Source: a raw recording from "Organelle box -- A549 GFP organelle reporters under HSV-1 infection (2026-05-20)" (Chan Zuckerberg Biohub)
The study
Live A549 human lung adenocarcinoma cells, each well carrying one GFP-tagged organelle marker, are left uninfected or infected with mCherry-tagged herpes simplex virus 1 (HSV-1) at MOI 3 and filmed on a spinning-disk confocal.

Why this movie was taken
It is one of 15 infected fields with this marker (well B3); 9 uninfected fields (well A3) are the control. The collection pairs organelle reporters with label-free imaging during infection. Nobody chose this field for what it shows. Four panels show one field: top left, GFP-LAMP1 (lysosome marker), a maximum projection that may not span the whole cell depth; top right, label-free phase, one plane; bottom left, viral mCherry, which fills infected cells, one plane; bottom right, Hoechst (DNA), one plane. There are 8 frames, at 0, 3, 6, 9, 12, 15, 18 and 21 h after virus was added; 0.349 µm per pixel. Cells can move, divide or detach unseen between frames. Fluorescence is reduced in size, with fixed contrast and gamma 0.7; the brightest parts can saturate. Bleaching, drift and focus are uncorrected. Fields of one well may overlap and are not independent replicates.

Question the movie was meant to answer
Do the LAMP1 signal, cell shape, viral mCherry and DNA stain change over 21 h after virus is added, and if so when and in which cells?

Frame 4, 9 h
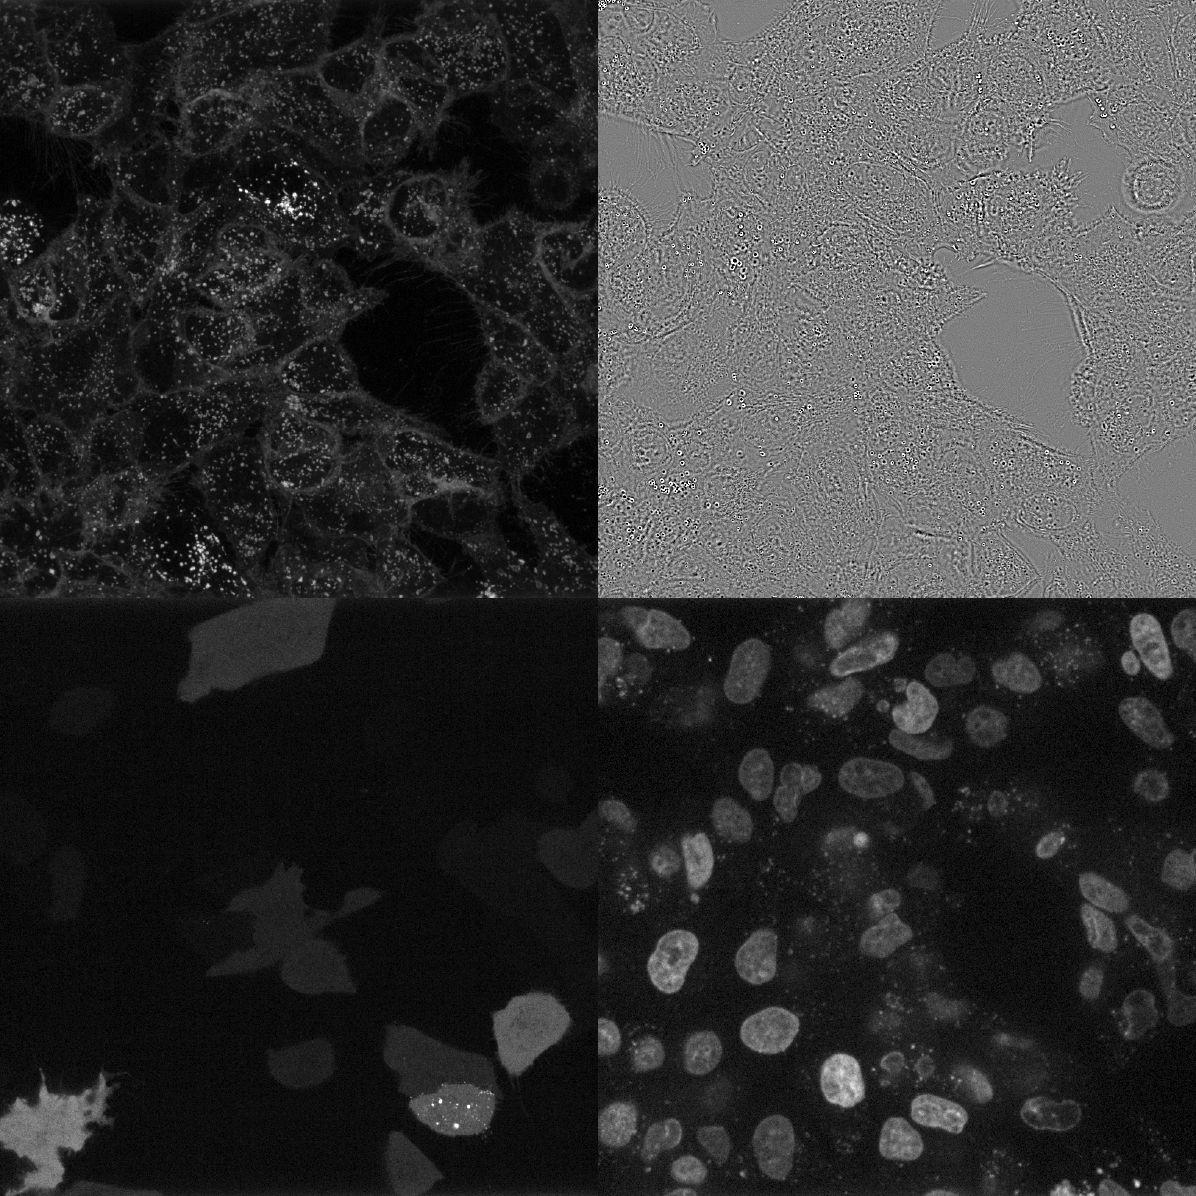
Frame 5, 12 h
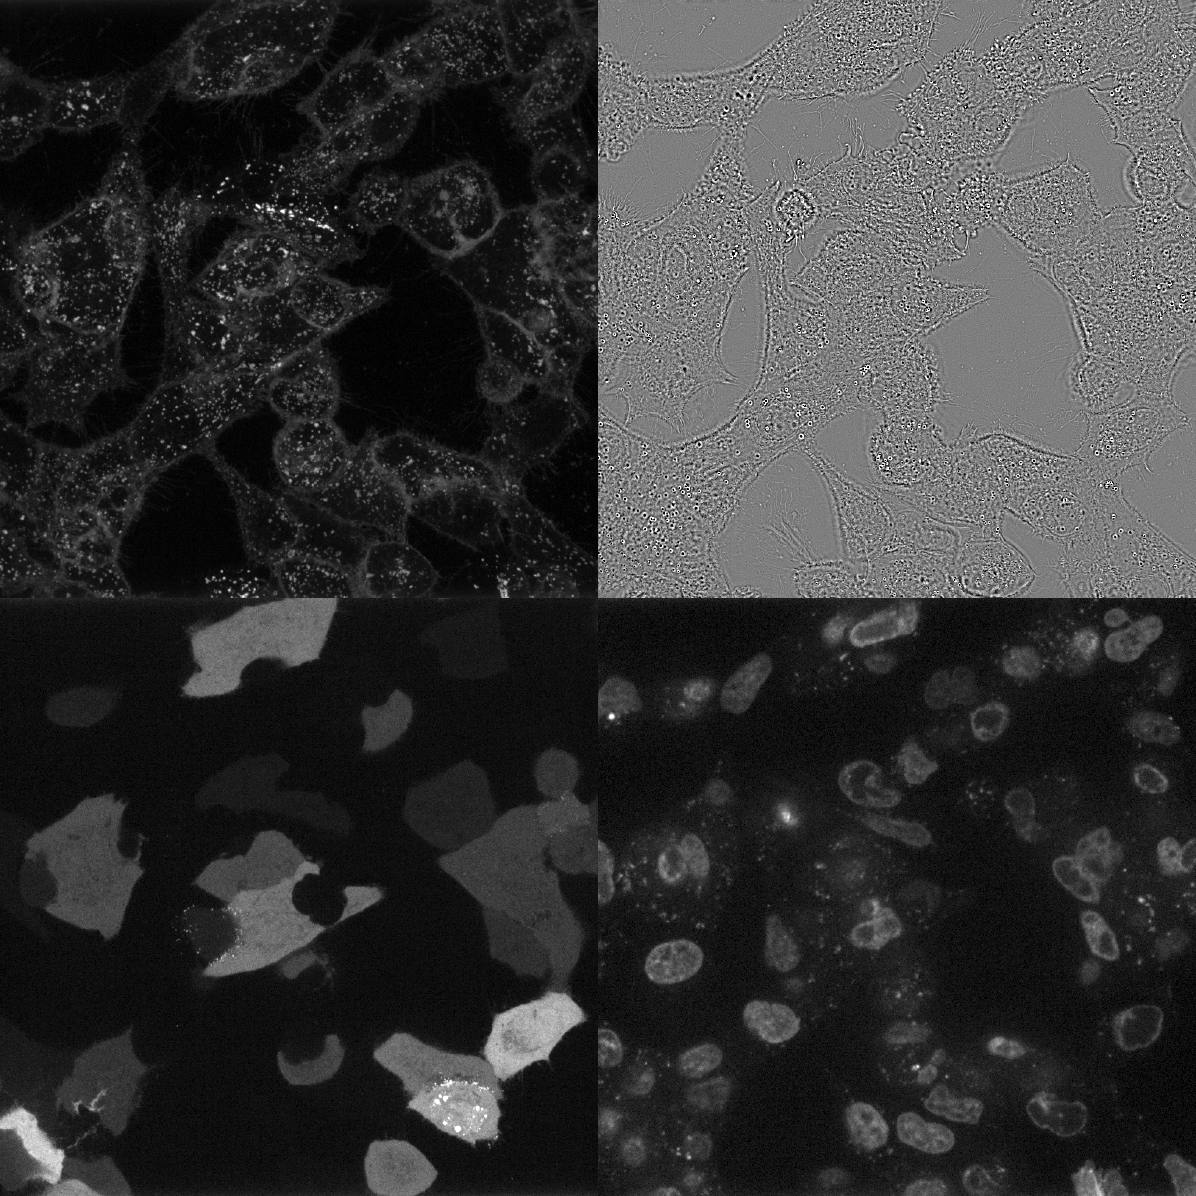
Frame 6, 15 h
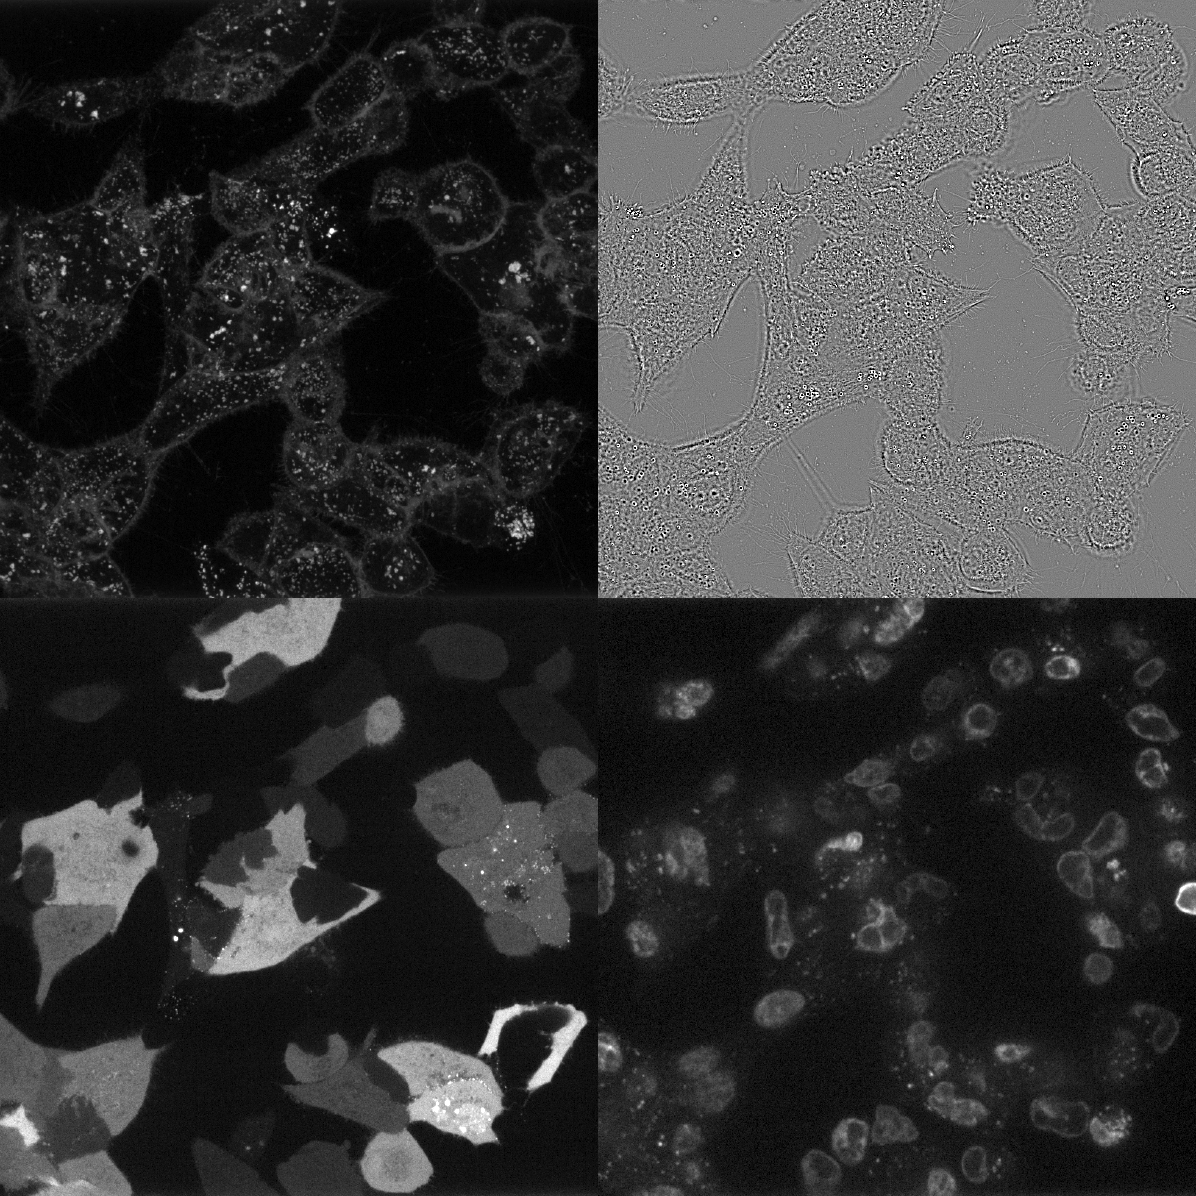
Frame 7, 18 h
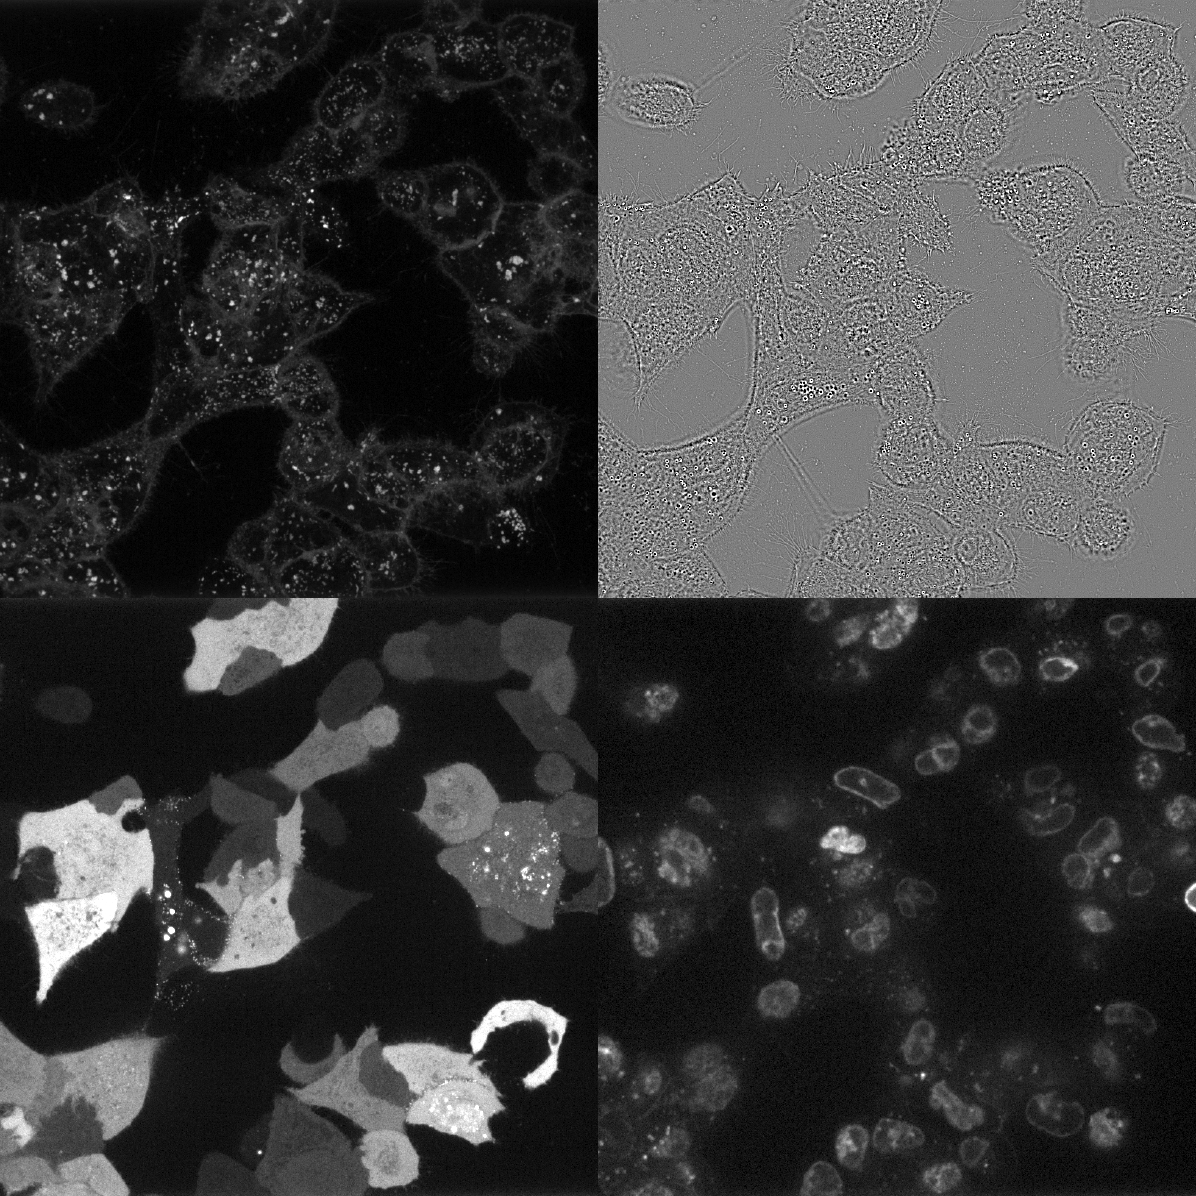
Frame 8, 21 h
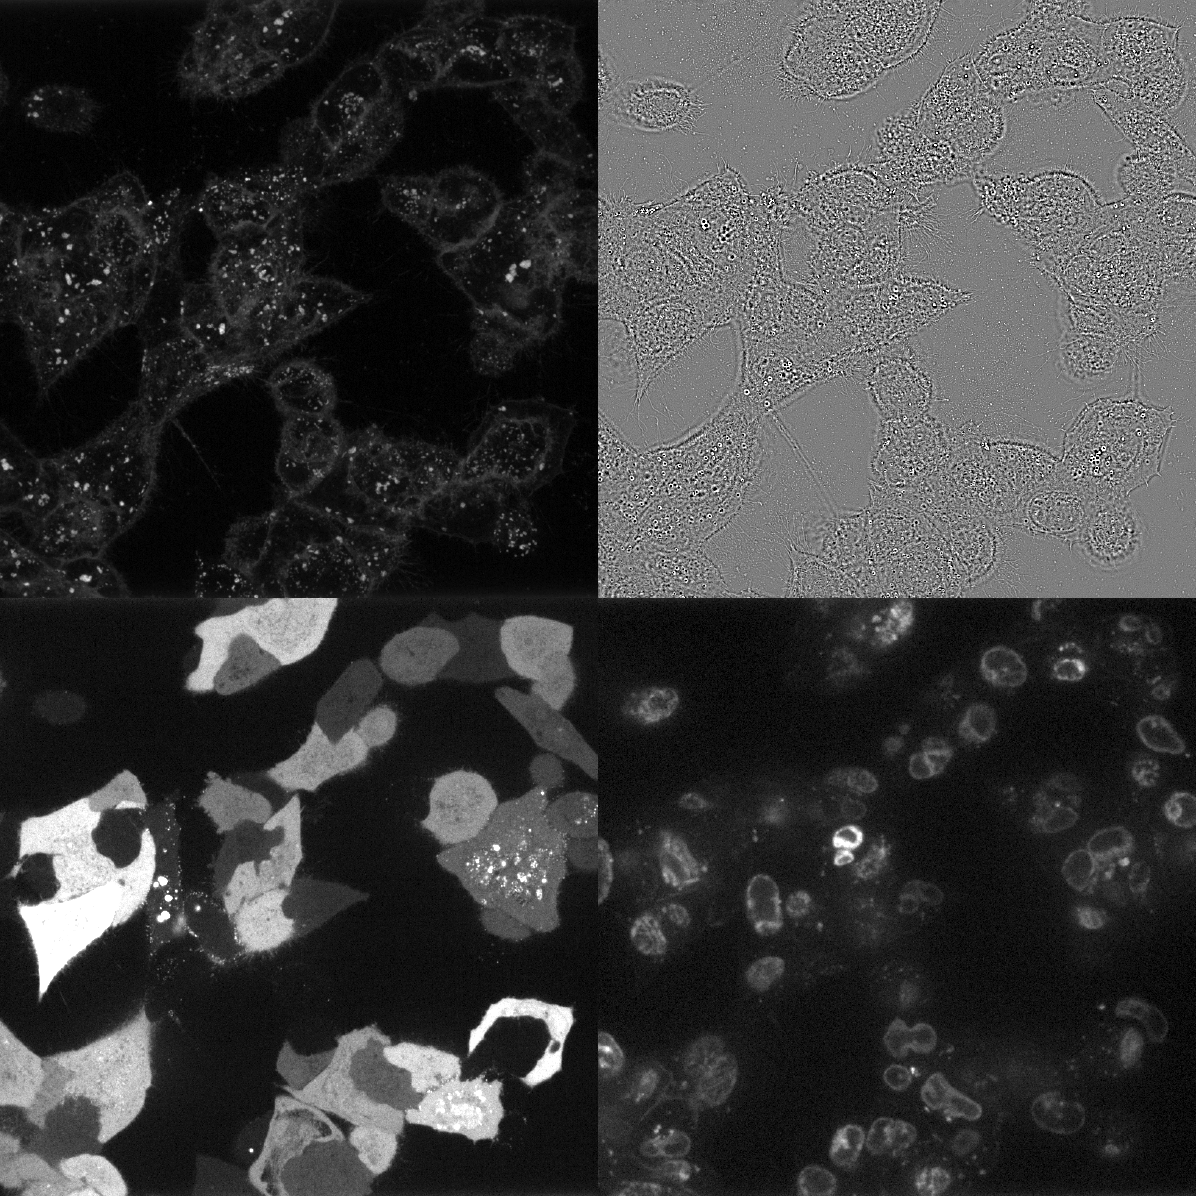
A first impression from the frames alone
A cell with very low diffuse mCherry accumulates large, bright mCherry specks. Seen: diffuse reporter stays low from 15 to 21 h while specks become larger and brighter, exceeding the cell's own cytoplasm many-fold by eye. Bright neighbours on either side have much more reporter but few such specks. Inference: the specks may be material taken from bright neighbours (trogocytosis, debris uptake or fragments left on retraction fibres) rather than the cell's own expression. Established: mCherry resists acid and proteolysis, so swallowed mCherry can persist in endolysosomes. Alternatives are aggregation after translation falls, or viral assemblies.

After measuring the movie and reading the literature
Bright viral specks sit inside the nucleus
In two closely examined herpesvirus-infected cells, most of the large bright red specks lie over the cell's own nucleus once its DNA has moved to the rim, so they look like virus-made nuclear clusters and not material swallowed from neighbours.

What cannot be shown comes first. Nothing here identifies the specks' molecules, and a field-wide census found nuclei with two or more specks no more often than shifted masks did (3/29, 4/25, 7/25 and 0/23 nuclei at 21 h against 11, 20, 21 and 4%). The claim below covers two cells picked by eye.

The first reader saw a thin, dim infected cell between bright neighbours gather very bright mCherry specks, and suggested it had taken up pieces of those neighbours. The specks are real: none at 9 h, none in the nucleus at 12 h, then appearing and growing from 15 to 21 h, at least ten-fold above the cytoplasm. The diffuse signal is not flat: it rises about four-fold above background.

Location argues against uptake. Over hand-fitted nuclear outlines, the large specks number 2/3, 6/8 and 3/3 at 15, 18 and 21 h, though only 18 h exceeds chance at p<0.05; small specks are not enriched. They appear in the same three-hour interval in which the DNA of this nucleus moves to its rim, the established look of advanced HSV-1 infection.

A cleaner cell lies in B_3_9. At 9 h, 14 of 15 specks lie over its rimmed nucleus, which is 45% of the cell. At 6 h no mCherry is visible around it, and at 9 h no bright cell touches it, so no donor is seen: the first reader's own refutation test, met once. At 12 h the nuclear excess is no longer significant. Two uninfected fields had no specks.

Evidence against: LAMP1 is neither raised nor lowered at nuclear specks, but it is raised at two blobs outside the main cell's nucleus (55 against 31.5 and 33 against 27 at 18 h), as uptake could give. Edge and cytoplasmic specks remain undecided.

Could processing make this? mCherry and Hoechst are single planes, so projection did not create the overlap, but depth is untested. Saturation inflates size and hides specks in bright cells; GFP is a projection, which weakens the LAMP1 comparison. Three-hour gaps hide how specks arise.

The best account, inferred, is the cell's own viral mCherry in nuclear bodies, perhaps capsid-protein aggregates, which HSV-1 with fluorescent VP26 is known to make (PMC3432071). The record does not name the construct, and even filling of most cells does not fit a simple capsid fusion. Little is new. Naming the construct and staining VP5 would settle it; until then, check specks against Hoechst before calling them uptake.

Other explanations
Uptake from neighbours (trogocytosis, debris, endolysosomes), large specks in the two cells: against, nuclear position and no visible donor in B_3_9. The main cell does touch bright neighbours, so there the case rests on position alone. LAMP1 is neutral, not depleted: nuclear specks at 15 h are 27.5 and 17 against local rings of 25 and 16; at 18-21 h 10-18 against 10-20. Going against my reading: the blob just outside the nucleus has LAMP1 42.5 against 36 (15 h) and 55 against 31.5 (18 h), and a lower one 33 against 27 (18 h), as uptake could give. GFP is a projection, mCherry one plane. About 8%.
Uptake or virions on membranes, small edge and cytoplasmic specks: undecided.
Non-specific mCherry aggregation, non-capsid: diffuse mCherry is rising, not falling, when specks appear. About 5%; other viral nuclear bodies remain open within the 85%.
Artefact (misregistration, bleed-through, display): field-wide best offset (2,6) px in main and (-2,-2) px in B_3_9, but correlations are weak (0.10, 0.15); Hoechst is not raised at specks. Under 2%.
Mixed virus stock or co-infection: may explain why few cells have specks; untestable here.

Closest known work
Nearest: PMC3432071 (opened as passages; figures not seen). HSV-1 with fluorescent VP26 forms large nuclear aggregates (25% of nuclei by 6 h, 70% by 10 h for one GFP strain), also late with untagged virus and mRFP-VP26; they contain capsid proteins but often no capsids; cytoplasmic capsid dots are also seen. Same: large nuclear and small cytoplasmic specks, varying between cells. Differs: known construct, Vero, RPE and other cells, mostly fixed; here live A549, unknown construct, even filling in most cells, and far fewer cells with specks. Left as new: only that this archive's mCherry shows such specks in some cells.
PMC7948757 (opened as passages): HSV-1 reporters including eYFP-VP26/gM-mCherry live at MOI 3; infection stages are asynchronous between cells; chromatin is displaced to the nuclear periphery.
PMC12716837 (opened as passages): eYFP-VP26 capsids in nuclei; eYFP-VP26+/gM-mCherry+ particles between cells.
PMC2913958 (not opened, abstract): VP26 mutation gives nuclear capsid aggregates.
PMC3116869 (not opened, abstract): pseudorabies VP26-mRFP accumulates in nuclei while a second reporter fills cells.

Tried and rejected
Blob detector 1 was contaminated by bright-cell corners; discarded. Ring-contrast detector misses clustered large specks, including in the dim cell; field-wide in main at 12-21 h it gives large specks 0.27-0.50 over nuclei (shifted mean 0.16-0.29, often inside the shifted range) and small 0.41-0.67 over all frames tested (shifted 0.22-0.32): mild at best. Automatic nuclear outlines merged neighbours and failed on the bottom-right bright cell (1/5 large and 2/12 small inside an incomplete outline); replaced by hand ellipses, which lowered the counts from 3/3, 7/8, 3/3 to 2/3, 6/8, 3/3. Census of nuclei with >=2 specks: not above a shifted control; it shares the detector's misses and failures on rimmed nuclei, so it is a null result of limited power. The 'LAMP1-negative' argument was dropped: LAMP1 at specks equals the local ring. The two cells were picked by eye, so their p values are descriptive.

